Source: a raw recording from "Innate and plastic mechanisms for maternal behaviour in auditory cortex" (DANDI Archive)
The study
Pups away from the nest emit ultrasonic distress calls, and virgin females co-housed with a mother and litter can come to retrieve them. The authors imaged excitatory or inhibitory neurons of the auditory cortex in female mice during tones, pup calls and tempo-morphed calls, to ask how much call sensitivity is innate and how experience and oxytocin shape it.

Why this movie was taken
It is one of many recordings, not chosen for what it shows. Mouse NV115 (C57BL/6), a co-housed virgin tested for retrieval every 12 h, was imaged in vivo when she had just begun to retrieve; other sessions cover earlier stages. The single grey panel is two-photon imaging of a calcium indicator (type not recorded) in excitatory neurons; a cell brightens as calcium rises with firing. The session label lists calls 71b and 61f (prototypical, with the most common interval between syllables) and j22 (non-prototypical); sound times are not stored, so no change can be tied to a call. The clip is 232 frames, about 0.26 s apart (59.14 s), from the middle of a 1220-frame recording. A 3-frame running mean (0.8 s) and slight smoothing blur fast events; contrast is fixed. Motion and bleaching are uncorrected, scale is unknown, and the view may be rotated or mirrored.

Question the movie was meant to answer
Do excitatory neurons in this field change in brightness while pup calls are played, and if so which cells and when?

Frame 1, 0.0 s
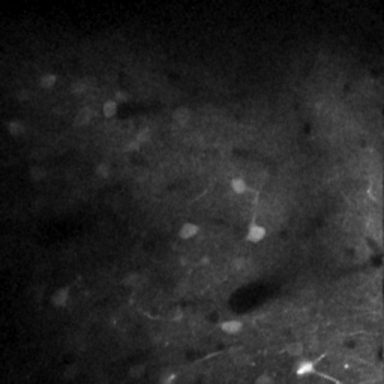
This is a patch of auditory cortex in a living female mouse, where excitatory neurons carry a calcium indicator. When such a neuron fires, voltage-gated channels admit calcium, the indicator binds it and the soma brightens, then fades over a second to several seconds as pumps and exchangers clear the calcium and the indicator lets it go. In awake rats, a sound drives high firing in fewer than 5% of auditory cortical neurons at any instant [PMC2214813]. The recording asks which of these cells respond to pup calls in a virgin who has just begun retrieving, with inhibition and oxytocin known from other studies to shape such tuning.

At the start, a few somata stand out from many faint ones. The brightest, near the margin of the view (the edge neuron), has thick glowing dendrites, and two mid-field neurons extend thin processes that meet or merely cross in this plane. Their fill could mean recent firing, high resting calcium or simply strong indicator expression; one frame cannot separate these. Diffuse glow between somata probably comes from unresolved dendrites and axons. The dark elongated gap below the mid-field pair is probably a blood vessel, since plasma and blood cells lack the indicator. Fainter neurons may be quiet, weakly expressing or slightly out of focus, so this frame serves as the reference for later changes.

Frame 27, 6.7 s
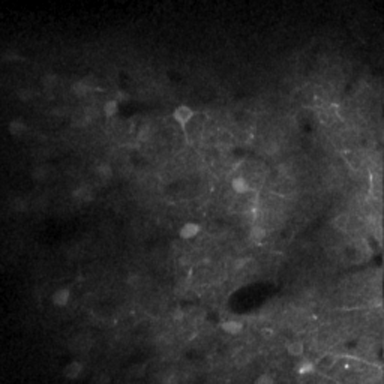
Different excitatory neurons are active in turn here. The lower cell of the mid-field pair and the bright edge neuron fade over several seconds, probably because earlier firing has ended or is tapering off and a large calcium load clears slowly. Their initial glow was therefore partly calcium, not just expression. The upper cell of the pair and the neuron beside it hold steady, and the vessel keeps its outline, arguing against bleaching or a large focus change.

Near 4.4 s, calcium signal rises in thin processes around the pair, with small rises in two faint somata in the far part of the field, then mostly subsides. From about 6.4 s, a previously faint neuron above the pair lights up as a ring with a thick dendrite, while neurites brighten across much of the field. The ring means that the cytoplasm gained calcium before, or more than, the nucleus. Such scattered, near-simultaneous brightening suggests shared synaptic drive, perhaps sound-evoked or spontaneous; the tissue hardly moves in these seconds, so displacement explains little of it.

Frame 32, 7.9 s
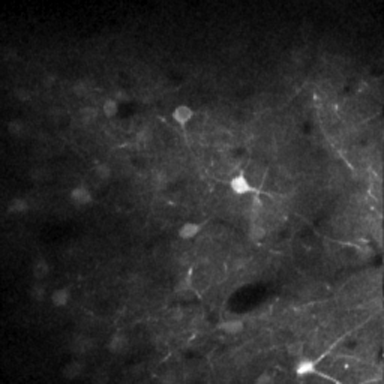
Several excitatory neurons fire almost together, the strongest surge so far. The ring-shaped neuron above the pair starts first, near 6.4 s, three faint somata in the far part of the field follow within half a second, and the upper mid-field neuron and the edge neuron climb steeply from about 7 s. Both large cells light up their thick dendrites along with their somata, as expected when spikes travel back and open calcium channels there. The glow between the somata rises too, so many unresolved neurites are active as well.

The cortex itself stays still: the vessel, the small dark profiles and the steady neuron beside the pair keep their places and outlines, so these rises are calcium entering cells already in the plane. A vessel end that looks altered lies where a neurite lights up across it. Some fine processes flash and fade within a second while others come up, which probably reflects different cells active at slightly different moments; a movement much smaller than a soma could add to that.

This strengthens the idea of shared drive. Whether a sound supplied it, or a spontaneous bout of cortical activity, cannot be told here.

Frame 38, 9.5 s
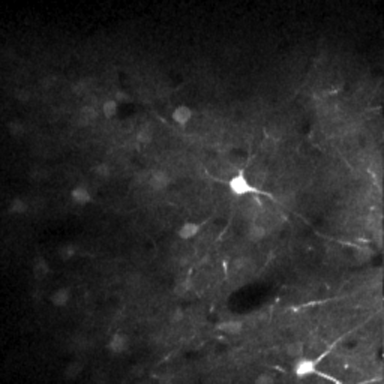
The neurons that have just fired are now at the top of their calcium load or past it. The upper mid-field neuron and the edge neuron saturate by about 8 s, so further firing in either soma would be hidden, and the upper cell shows dendrites on several sides, one apparently running toward the long process beyond it. Faint somata in the far part of the field peak between about 8 and 9 s, so the surge recruited small, dim cells too.

The ring-shaped neuron is already declining and changes from a ring to an evenly filled disc. At 7.1 s its rim outshone its centre; by 8.7 s the two match. Calcium probably reaches the nucleus later than the cytoplasm and meets indicator there. In cultured hippocampal neurons nuclear calcium likewise rises last [PMC9795003], and such indicators can accumulate in the nucleus [PMC5904127]. Its descending dendrite fades first, consistent with faster clearance from a thin process.

The thin upright process that crossed the upper cell's dendrite fades as that dendrite strengthens, so it probably belongs to another neuron. The steady neuron beside the pair brightens only slightly.

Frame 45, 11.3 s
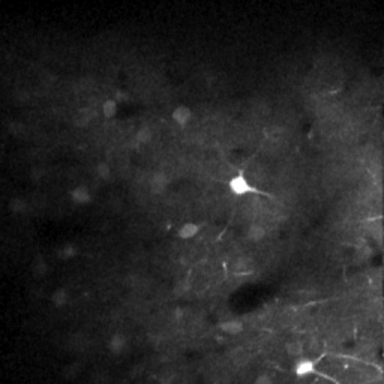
The surge is over and calcium is being cleared, sooner from thin dendrites than from somata. The long process beyond the upper mid-field neuron fades, first near the soma and last at its far end, while that soma and the edge neuron stay near saturation. Thin dendrites have more membrane for their volume, so pumps can empty them sooner, and saturation hides any early decline in the two somata. The ring-shaped neuron and the faint far somata keep dimming, as they would if firing had stopped.

The edge neuron's straight dendrite gives way to a curved one starting from the same stub, and a short process appears above the vessel. These may be different branches or neighbours active at different moments; a very small change of depth could also swap one thin dendrite for another. It would have to be small, because the vessel and other dark profiles do not change.

No new soma clearly starts to fire in this interval.

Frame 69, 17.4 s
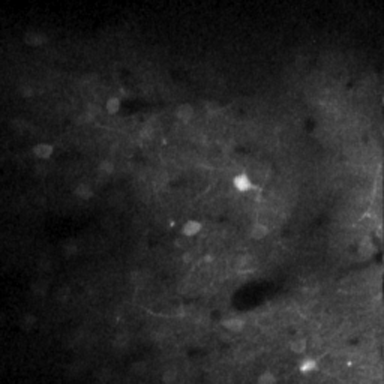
The two brightest neurons are slowly clearing calcium. The edge neuron leaves saturation near 13.5 s and the upper mid-field neuron near 15.3 s, and each keeps its place and soma outline as it dims and its dendrites fade. Their half-decay, about 8 s from the peak, is long for a single brief burst, so continued firing, slow clearance or strong indicator buffering may stretch it. The ring-shaped neuron, level with the dark streak, returns toward baseline too.

Other cells take over. Short neurites near the vessel and the margin brighten around 12 to 16 s, then subside. A soma near the far margin, previously barely visible, steps up near 16.3 s and again from about 17 s as a small ring, so it has probably fired, and thin neurites elsewhere light up by 17.4 s, including one reaching the faint lower cell of the pair.

The tissue slips sideways slightly from about 12.5 s, but the vessel and other dark profiles keep their shapes, so the slip lies mostly within the plane. The steady neuron beside the pair barely changes, so bleaching is not the main cause of the fading.

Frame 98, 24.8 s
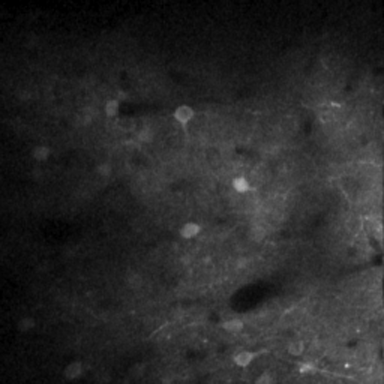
Two excitatory neurons have very probably just fired. From about 22.6 s, the neuron above the mid-field pair, the one that lit up near 6.7 s, again becomes a bright ring with a dendrite descending toward the pair, and it rises in a second step near 24.5 s. At that second step a soma between the vessel and the edge neuron lights up with its dendrite. The vessel and the steady neuron beside the pair keep their outlines, so calcium entry explains these sudden local onsets better than a depth shift.

Earlier in this interval, the far-margin soma that began near 17 s peaks at about 18 s and then decays, and two faint somata near the vessel's side of the margin flicker up near 20 and 22 s, so single cells keep firing between the larger surges. The upper mid-field neuron dims steadily to near its opening level and the edge neuron falls to a dim soma with a thin process, both still clearing calcium.

The tissue is displaced sideways slightly until about 23.5 s and then returns, without changing the dark profiles. Sound timing is unknown, so what drove the paired onset remains open.

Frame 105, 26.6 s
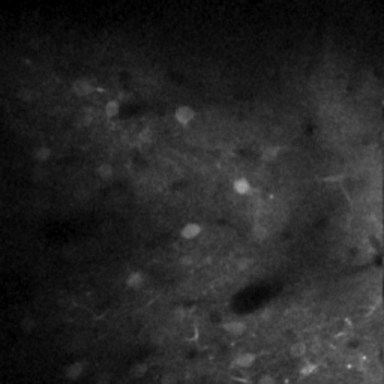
The surge that began near 24.5 s spreads to more neurons and then decays. A soma beyond the upper mid-field neuron, slightly out of focus, lights up with several radiating, beaded dendrites, clearest around 25.3 s, one of which runs toward the bright neuron without showing any connection. Dendrites and soma brighten together in place and the dendrites fade first, leaving a faint soma, as expected of back-propagating spikes followed by faster clearance from thin processes.

The ring-shaped neuron and the soma near the edge neuron peak near 25 s. The first again turns from a ring into an evenly filled disc and loses its descending dendrite, repeating what followed 6.7 s, probably because nuclear calcium catches up while the cytoplasm empties. The second loses half its signal in about 1.5 s, much faster than the large cells after 8 s, which fits a shorter burst.

A soma between the steady neuron and the far margin rises from about 24.8 s to a peak near 26.3 s, so it has probably fired too. Neurites near the margin trade brightness, but the vessel stays put, so little of this needs movement.

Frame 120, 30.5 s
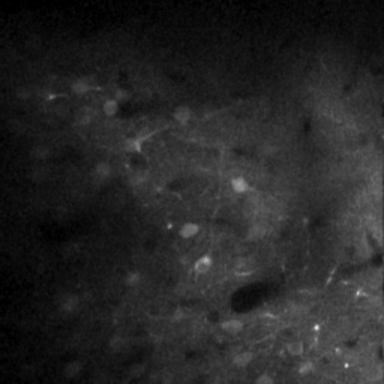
A new group of excitatory neurons fires, in sequence rather than at once. A soma near the dark streak, toward the far margin, rises from about 26.4 s to a peak near 28 s with a small bright process, while the neurites visible at 26.6 s fade. From about 28.7 s another set of neurites lights up, and by 29.7 s a neuron between the steady neuron and the vessel becomes a bright ring with short branches and a thin process running up past the upper mid-field neuron. Soma and process rise almost together, as expected when spikes travel back into a dendrite, and the process then weakens while the soma stays bright. A faint soma nearer the margin rises at the same moment.

By 30.5 s a different cell, beneath the neuron that was ring-shaped at 24.8 s, lights up with a branching dendrite. That earlier ring neuron meanwhile dims toward baseline, as its calcium clears.

The vessel and the steady neuron barely change and the tissue moves very little, so firing explains this interval well. Surges like these recur every few seconds at uneven intervals; sound, behaviour or spontaneous activity could each drive them.

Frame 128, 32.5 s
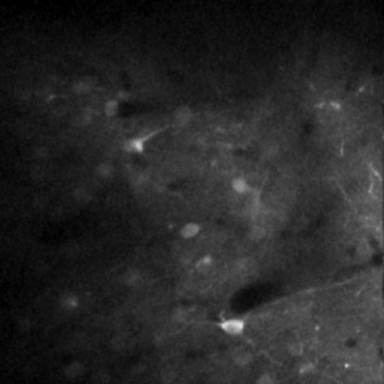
The excitatory neuron just below the vessel has very probably fired, the clearest single onset so far. Its soma was already in the plane as a faint, steady disc until 31.7 s, then brightens sharply by 32.3 s and further by 32.5 s in the same place. A long dendrite running along the vessel's flank toward the margin and short processes on the opposite side brighten with it, as expected if spikes travel back into the dendrites and open calcium channels there. The vessel and the steady neuron beside the pair barely change, so refocusing is unlikely.

The cell with the branching dendrite, beneath the neuron that was ring-shaped at 24.8 s, brightened earlier, peaking near 31.3 s, while the ring-like cell beside the vessel fades over two seconds, consistent with calcium clearance. These neurons are thus active in turn, about a second or two apart. Some neurites near the margin brighten as others fade, probably belonging to other cells with their own timing.

Firing that passes from cell to cell like this could reflect different parts of one sound sequence or spontaneous activity; nothing in the movie separates them.

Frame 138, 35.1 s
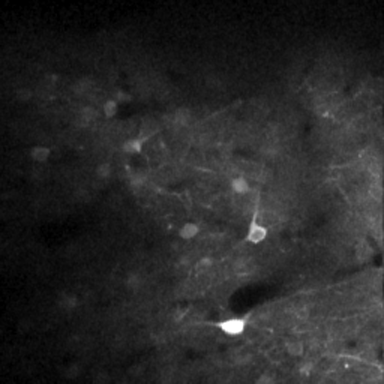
The neuron below the vessel keeps a high calcium load, probably from continued firing: its soma saturates by about 33 s and stays so, which hides any decay. Its flank dendrite peaks near 33.5 s and has largely faded by 35.1 s, so calcium leaves the thin dendrite while the soma stays full. A branched dendrite nearer the margin brightens around 33.8 s, then fades, while the vessel and neighbouring somata stay still, so this may be local calcium or another cell's dendrite.

A second neuron then fires. It is the lower cell of the mid-field pair, bright at the opening and faint since: at 34.3 s it is only a blur, by 34.6 s a faint ring and by 35.1 s a bright one, with a dendrite rising past the upper mid-field neuron. The ring means its cytoplasm has filled with calcium ahead of its nucleus.

Other neurons join it. Neurites light up across the field, and the far-margin soma that fired near 17 s brightens again. The tissue moves very little while this happens, so the shared onset is better explained by common drive than by refocusing.

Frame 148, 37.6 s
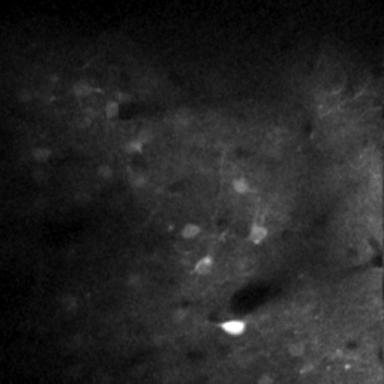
An excitatory neuron fires for the second time. It is the cell between the steady neuron and the vessel that lit up near 29.7 s; it had faded to a faint spot, begins to rise near 36.5 s and by 37.6 s has a bright soma and the same kind of thin process rising toward the level of the upper mid-field neuron. Soma and process brighten together in place, which favours spikes invading the dendrite, and the repeat shows that single cells in this field can be driven again within about eight seconds.

The lower cell of the pair peaks near 35.3 s, then declines. By 36.4 s it is a dimmer, nearly filled disc, as expected once calcium reaches the nucleus and the cytoplasm empties.

A brief tissue movement is mixed in between about 35.7 and 36.5 s, when a small bright spot near the edge neuron dims by almost half and the somata slip slightly. Just after it, two fine parallel processes replace the lower cell's single dendrite, which a small change of depth explains better than calcium. The neuron below the vessel stays saturated although its dendrites have faded.

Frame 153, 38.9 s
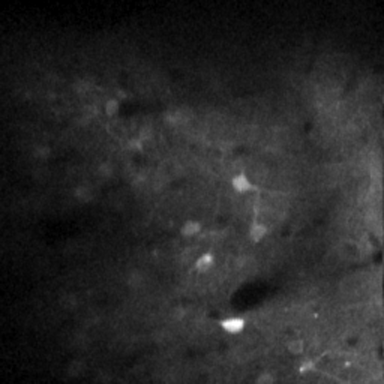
The upper mid-field neuron has probably fired modestly, together with the edge neuron. From about 37.9 s the upper cell rises by roughly a third, with a side process, and from about 38.1 s the edge neuron gains a brighter soma and branching dendrites, while a faint soma in the far part of the field climbs too. These same three cells rose together between 6.7 and 8 s, so they may share an input. The rise starts before the tissue slips, which happens only from about 38.5 s, so movement does not account for it.

The lower cell of the pair goes on dimming, its two fine processes now giving way to one thicker dendrite. That swap suits a small change of depth or the return from one, because its soma shows no new calcium. Its dendrite meets the upper neuron's side process in projection, which does not show a connection.

The cell that fired at 37.6 s keeps a bright soma but loses its rising process, consistent with faster clearance from the dendrite. The neuron below the vessel is near saturation without its dendrites and starts to dim by 38.9 s.

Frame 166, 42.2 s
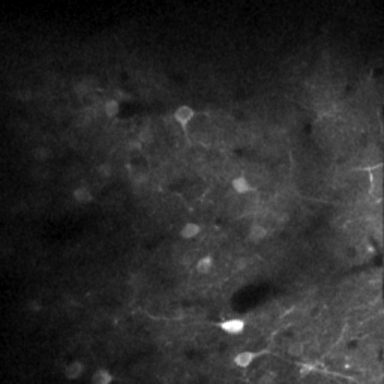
Several excitatory neurons fire in one shared surge near 42 s, after the tissue slips sideways and back. The slip, about one percent of the field's width, peaks near 39.3 s and is over by 41.8 s; the vessel keeps its shape, so most of it lies within the plane.

The neuron below the vessel, which had left saturation near 39 s and lost about a fifth of its signal, probably fires again. A short process and then a long one at its pole brighten from about 40 s, and its soma climbs back to saturation between 41.3 and 42 s. In cultured hippocampal neurons calcium also rises in dendrites before the cell centre [PMC9795003].

Between 41.7 and 42.2 s, the ring-shaped neuron above the pair goes from barely visible to bright with its descending dendrite, and the soma between the saturated cell and the edge neuron lights up with a branched dendrite. These two rose together at 24.8 s as well, so they probably share an input. A soma near the far corner had been rising since about 39.5 s, and dendrites near the edge neuron are brightening. The cell active at 37.6 s now dims as its calcium clears.

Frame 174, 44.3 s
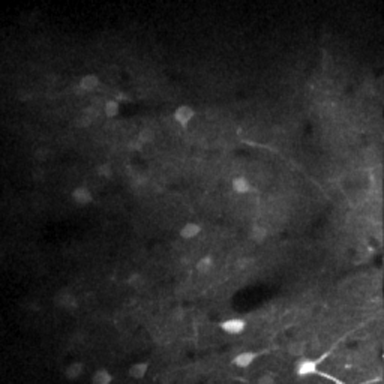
The surge near 42 s reaches more neurons, and the edge neuron of the opening fires strongly. Between 42.3 and 43.1 s it goes from a tangle of bright dendrites to a saturated soma with two thick dendrites, in the same place and with the same branches as at the opening, so soma and dendrites have filled with calcium. A faint soma in the far part of the field, which also rose with it near 8 s, climbs again, and another soma between the far corner and the vessel begins to brighten near 43.5 s. The cortex stays still, so these are new signals in cells already in the plane.

The ring-shaped neuron and the soma beside the edge neuron peak near 42.6 s and turn from rings into filled discs, and the ring neuron loses its dendrite, as it did after 6.7 and 24.8 s. In both, the centre overtakes the rim within about a second, as expected if calcium reaches the nucleus late and leaves it slowly.

The neuron below the vessel leaves saturation near 43.6 s and loses its long process. A long process beyond the upper mid-field neuron lights up from 43.5 s, its parent cell not identified.

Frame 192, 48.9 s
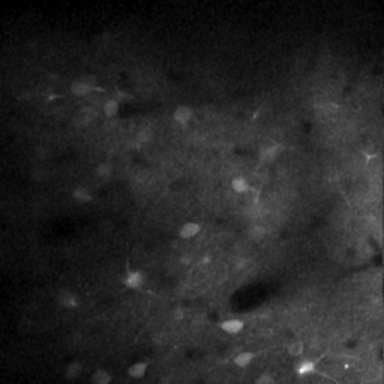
The neuron below the vessel is clearing its calcium at last. It has dimmed steadily since about 43.6 s, with its soma outline unchanged beside a steady vessel, so falling calcium fits better than bleaching or loss of focus. The edge neuron leaves saturation near 47 s and loses its straight dendrite while a curved one brightens for a few seconds, as after its rise at 8 s.

A soma between the far corner and the vessel steps up at 44 s and again to a peak near 46.9 s. A new surge follows. Branches light up below the upper mid-field neuron at 47.4 s, then the soma beyond that neuron shows its radiating dendrites by 48.1 s and weakens by 48.9 s; this is the cell that fired near 25.2 s. A soma between the steady neuron and the far margin, a faint blur until about 46.9 s, becomes bright with its own radiating dendrites. It too rose just after 25 s, so the same two cells have fired close together twice, some 22 s apart.

The tissue barely moves, and soma and dendrites rise together, so calcium entry explains both better than refocusing.

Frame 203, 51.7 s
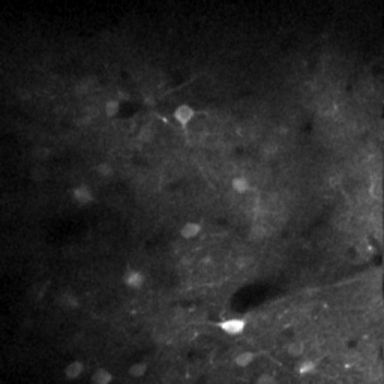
The neuron below the vessel fires again, in a surge shared by several cells. Its soma keeps the same place and outline, dim through 50.7 s and only slightly brighter by about 51 s, then saturates by 51.7 s. Its long dendrite along the vessel's flank and a short process on the opposite side brighten too, matching the 32.3 s event and consistent with spikes invading the dendrites. The neuron above the mid-field pair becomes a bright ring from about 51 s, with descending and sideways processes, for the fourth time, and two somata near the far corner and one farther up the same margin rise within half a second of it.

The cortex stays in place. The upper mid-field neuron and its steady neighbour hold level, and the dark streak near the ring neuron only looks shorter because neurites light up across its far end, as they did near 8 s. The cell with radiating dendrites loses them and becomes a filled disc before these onsets, as dendrites clear first.

The vessel neuron and the ring neuron also rose together near 42 s, which suggests that they share an input; sound or spontaneous activity could provide it.

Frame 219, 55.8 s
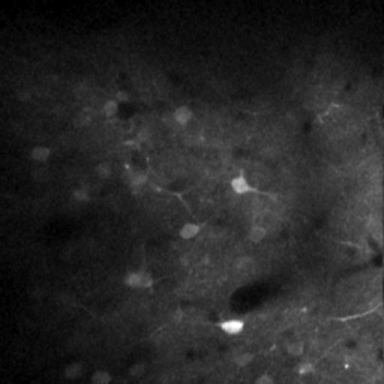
The upper mid-field neuron fires as the previous surge clears. From 51.7 to 54.5 s the ring neuron above the pair dims into a filled disc and loses its processes, and the long dendrite along the vessel's flank fades while its soma stays saturated, so again thin dendrites empty before somata. The vessel neuron leaves saturation only near 55.8 s.

Between about 53.3 and 54.5 s, the soma near the far margin that rose near 17 and 35 s brightens a third time. Beside the soma between the steady neuron and the far margin, a second lobe and an upright process emerge, perhaps a neighbouring cell. A branched dendrite near the pair grows clearer from 54.5 s.

Between 55.0 and 55.8 s, the upper mid-field neuron, until then moderate and steady, brightens in place along with upward and sideways dendrites, which suits spikes invading dendrites. New neurites light up near the margin at the same time. The vessel and the steady neighbour barely change and the tissue moves very little, so refocusing is a minor factor.

This is the cell's third rise, after those near 7 and 38 s, so its intervals are uneven.

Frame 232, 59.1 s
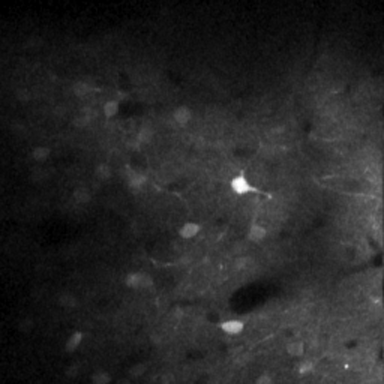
The upper mid-field neuron probably kept firing after its rise at 55.8 s: its soma saturates by about 56.3 s and stays so, hiding any decay. Around 56.8 s the lower cell of the pair follows, becoming ring-shaped and brighter, with a process rising toward that neuron's side dendrite, then dimming into a disc by 58.6 s. Calcium entering the cytoplasm first and the nucleus later would produce that order, as after this cell's rise at 35.1 s. The shared onset does not show that one drives the other.

An elongated soma near the far margin lights up from about 56.8 s, peaks near 58 s and starts to fade, so it has probably fired as well. Near the margin beyond the vessel, neurites brighten and fade in turn, with another pair by 59.1 s. The vessel and other dark profiles stay unchanged.

The neuron below the vessel has left saturation and dims with its outline intact, clearing the load from its rise at 51.7 s. It was saturated for about 4 s this time and for about 6 s after its first rise at 32.3 s. Without sound times, none of this can be tied to pup calls.

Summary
In auditory cortex, spikes let calcium into excitatory neurons, the indicator brightens, and pumps then clear the load. Here neurons fired singly and in shared surges, the largest near 7, 25 and 42 s. The edge neuron was bright at 0 s, saturated from 8 to 13.5 s, back to baseline by 30 s and saturated again from 43 s. The upper mid-field neuron saturated from 8 to 15 s, rose modestly near 38 s, then saturated from 56.3 s. The neuron below the vessel rose at 32 s with its long dendrite, again near 41.5 s, dimmed from 43.6 s and rose a third time by 51.7 s.

The lower cell of the opening pair faded early, then fired at 35 and 56.8 s; its steady neighbour hardly changed. The vessel, smaller dark profiles and this neighbour kept their outlines from 0 to 59.1 s, so the plane stayed close to one depth. Movement was slight: sideways slips near 12.5 to 23.5 s and 38.5 to 41.5 s, and a brief disturbance near 36 s. Somata that turned from rings into discs after each onset probably filled their cytoplasm before their nucleus, since nuclear calcium can rise late [PMC9795003].

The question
The movie answers it partly. Excitatory neurons clearly change brightness, with fast onsets and decays over seconds, in place and often with their dendrites. Examples are the neuron below the vessel (32, 41.5 and 51 s), the ring neuron above the pair (6.5, 23 to 24.5, 42 and 51 s), the edge neuron (7 and 42.5 s), the upper mid-field neuron (7, 38 and 55 s) and the lower pair cell (34.5 and 56.3 s), plus over a dozen fainter somata. Without sound times, nothing shows that calls caused these changes, or that cells distinguish prototypical from non-prototypical calls. Saturation and temporal averaging limit the timing and size of individual responses, and thin neurites could still be affected by very small movements.

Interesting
1. Some cells rose together more than once: the ring neuron with the soma beside the edge neuron (24.5 and 42 s), the upper and edge neurons (7 and 38 s), and the cell beyond the upper neuron with one on its far side (25 and 47 s). My guess is shared input, perhaps from the same sound repeated. Surges came at uneven intervals with no reliable rhythm; a weak tendency to recur after about 17.6 s was within chance. Aligning the full recording to sound times and body movement, with silent blocks, would test it.

2. Large signals lasted: the upper and edge neurons took about 8 s to halve after 8 s, while a smaller event in another cell halved in 1.5 s. Prolonged firing, slow clearance or strong indicator buffering could explain this. In trained mice, about 5% of layer 2/3 auditory neurons fire bursts to a learned sound [PMC7459331]. I am fairly sure of the long signal, not its cause. Cell-attached recording during imaging would separate these.

3. Dendrites often lit up with the soma, then faded while it stayed bright, as along the vessel's flank after 33.5 s. Back-propagating spikes with faster dendritic clearance explain this well; saturation of the soma exaggerates it. Confidence is moderate to high. Fast volumetric imaging with a calcium-insensitive second label would test it.

